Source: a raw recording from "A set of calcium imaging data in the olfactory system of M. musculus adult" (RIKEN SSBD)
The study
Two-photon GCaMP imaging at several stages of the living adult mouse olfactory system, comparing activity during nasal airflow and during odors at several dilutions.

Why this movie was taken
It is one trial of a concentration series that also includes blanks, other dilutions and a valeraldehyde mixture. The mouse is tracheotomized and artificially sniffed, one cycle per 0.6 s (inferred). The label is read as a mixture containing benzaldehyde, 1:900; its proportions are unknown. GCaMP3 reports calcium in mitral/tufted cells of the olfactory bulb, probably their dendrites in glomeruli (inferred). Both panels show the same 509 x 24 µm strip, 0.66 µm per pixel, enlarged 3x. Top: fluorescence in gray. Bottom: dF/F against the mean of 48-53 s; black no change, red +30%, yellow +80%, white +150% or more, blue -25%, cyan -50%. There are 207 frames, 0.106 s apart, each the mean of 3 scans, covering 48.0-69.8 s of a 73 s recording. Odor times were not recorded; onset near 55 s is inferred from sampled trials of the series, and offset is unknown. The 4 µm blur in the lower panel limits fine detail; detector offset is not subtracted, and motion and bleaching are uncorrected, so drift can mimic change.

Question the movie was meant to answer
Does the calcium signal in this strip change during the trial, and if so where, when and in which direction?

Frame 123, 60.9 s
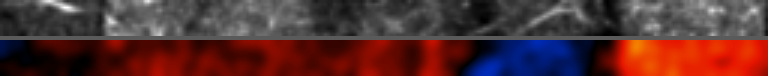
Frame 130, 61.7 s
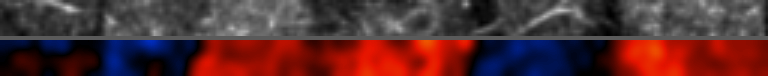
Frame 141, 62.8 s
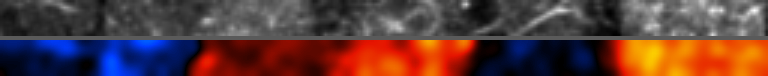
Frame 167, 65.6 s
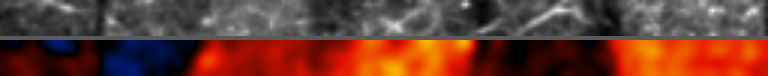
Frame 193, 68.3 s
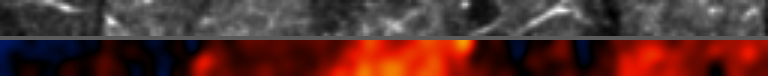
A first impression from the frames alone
Half-cycle sniff phase reversal after probable odor offset may be clean air washing out retained odorant. Frames, as measured in the notes: far tufts peak with the usual cycle up to about 61.2 s, skip the peak due near 61.8 s, then peak at 62.2 and 62.8 s and still at 68.8 and 69.3 s, about half a cycle from their neighbors. The switch takes about one sniff and then stays locked. Inference: with odor in the air each inhalation delivers odorant; after offset each clean inhalation could strip odorant from the mucus, so this glomerulus dips when its neighbors receive airflow drive and recovers between sniffs. This could explain both the reversal and the rebound from about 19% to 52%. Phase-shifted inhibition is the main alternative. Sampling at 0.106 s and an inferred sniff period limit precision.

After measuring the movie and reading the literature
Sniff rhythm flips half a cycle after odor
In two of two benzaldehyde-mixture trials in one mouse, one patch of the olfactory bulb stayed active after the odor probably ended but pulsed almost half a sniff out of step with its neighbors; the cause, including the proposed washing-out of odorant by clean air, is untested.

What cannot be tested comes first: no airflow, nasal odor, sensory-axon or inhibition record exists here, so the cause of this effect is open.

What is seen is firm. Before odor, every region of the strip pulses together once per artificial sniff (0.598 s). After probable offset near 61.3 s, the far region stays active but is 0.41-0.47 cycle from two reference neighbors in 8 of 8 windows, against 0.01-0.02 before. All its pixels share the shift, the independent color panel gives 0.45, and simulated averaging, decay and rebound give at most 0.04. The rebound from about 17% to 54% also holds. The missed beat is less sure, since steep decay could hide one.

The far region reversed in 2 of 2 benzaldehyde-mixture trials, in neither valeraldehyde trial and not in the blank; in one valeraldehyde trial it fell silent, so phase was undefined. Another region reversed after valeraldehyde 1:100. Across 24 region-trials, six were driven by at least 37%: three reversed clearly, one was weakly late, one was silent, and one kept a weak near-normal phase. None of the other 18 reversed. All three driven cases that kept an after-signal reversed, whereas eight of eight cases with a raised after-signal but no strong drive did not. This rule was found after the fact, in one mouse.

The reader's washout idea is not established. For it, the change comes at probable offset, and in the valeraldehyde case modulation fades with the tail. Against its simple form, after 1:300 the far region falls to about rest and climbs for some 4 s while already reversed, and another region is late while odor is presumably on. Retained odorant that first blocks sensory neurons, or odorant carried back by reverse flow, remains possible.

I favor (about 45%) a lost airflow response plus a late-phase after-response shaped by inhibition or delayed excitation. Airflow responses do collapse after strong drive in two other cases. But inhibition was not measured, neighbor amplitude did not predict the dips, and the loss inside the far region itself is inferred.

The nearest paper opened, PMC5179112, shows respiration gating mitral responses to the rest of the cycle; PMC6597857 shows clean-air suppression and PMC13066794 long OFF responses. What may be new is a lasting, region-specific half-cycle switch after odor. The probable source paper on phase coding could not be read and may already show it. Imaging sensory axons in this region, and stopping sniffs just after offset, would decide.

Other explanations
1. Simple clean-air washout, the reader's idea (about 12%). For: starts at probable offset; in B Val100 amplitude falls with the tail (3.5, 1.2, 0.35). Against: 4 s climb of F in Bz300 from about rest; amplitude there does not grow with the tonic level (3.6, 3.3, 2.7); late phase in A with odor presumably on. Disfavored, not excluded.
2. Washout from a blocked state (about 15%): retained odorant keeps sensory neurons depolarized and silent until cleared. For: later rebound at 1:300 than at 1:900 (about 66 against 63.4 s); long silence of F at Val 1:100. Against: no sensory-neuron data; does not fix the phase by itself; B Val100 decays without a rebound.
3. Odorant returned by reverse flow or from tubing (about 12%). For: naturally half a cycle late. Against: no flow record; does not explain the Bz300 climb.
4. Imaging or processing artefact (about 1%). Against: in-phase neighbors, color panel agreement, sub-regions, simulation, blank.
5. GCaMP3 slowness (below 5%). Same region was in phase before odor; a nonlinear change of kinetics was not tested.
About 10-15% is left for causes not listed.

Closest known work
Nearest opened: PMC5179112 (passages read). Respiration-driven activity gates evoked mitral responses to periods outside the respiratory burst, with inhibition as the modelled cause. Same: activity confined to the other part of the cycle. Differs: optogenetic input, no odor offset. Left as new: a post-odor, region-specific half-cycle switch that persists for seconds.
PMC6597857 (passages read): phasic suppression locked to inhalation, even of clean air, in some mitral/tufted cells. No post-odor switch in the passages read.
PMC13066794 (passages read): seconds-long, inverted OFF responses in mouse bulb, tentatively release from inhibition. 'Inverted' refers to population amplitude; no post-odor sniff phase in passages read.
PMC8059884 (passages read): glutamate input to these dendrites can return slowly after offset; no phase reversal in passages read.
PMC8578712, PMC6397952: passages read; suppression persisting after presynaptic block, and ON/OFF concentration-change coding per sniff.
PMC7335155, PMC13116878, PMC4672005, PMC3027679, PMC3610170: passages read, none shows this.
Iwata 2017: not opened, may contain it. PMC6474342, PMC3098702: tried, not open.

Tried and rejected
- Clock drift: rejected by same-window A+E reference.
- Gray-panel contrast or gamma: rejected, color panel gives the same phase. Its decoder uses the stated color anchors, median misfit about 2 of 255.
- One bright dendrite or mixed pixels: rejected by pixel map and sub-regions.
- Decay, rebound and averaging faking a flip: rejected, at most 0.04 cycle in 500 simulations.
- Motion: E shifts at most about 1.5 px in any trial (Val100), not tied to reversal. F itself was not registered, and depth motion was not measured.
- A clean one-beat skip: not upheld as certain.
- 'Strong drive always reverses': rejected, 3 of 6 clear.
- Cycle-by-cycle tracking of neighbors: no consistent relation, about 12 cycles, low power.
- Deconvolution (assumed tau 0.35 s, floor 8.5): a hint only.
- Stop-sniff test: apparent stop only in the blank near 70.2 s; odor excerpts end at 69.8 s.
- Ten searches used; a further query was refused, so 'not found' is weak.

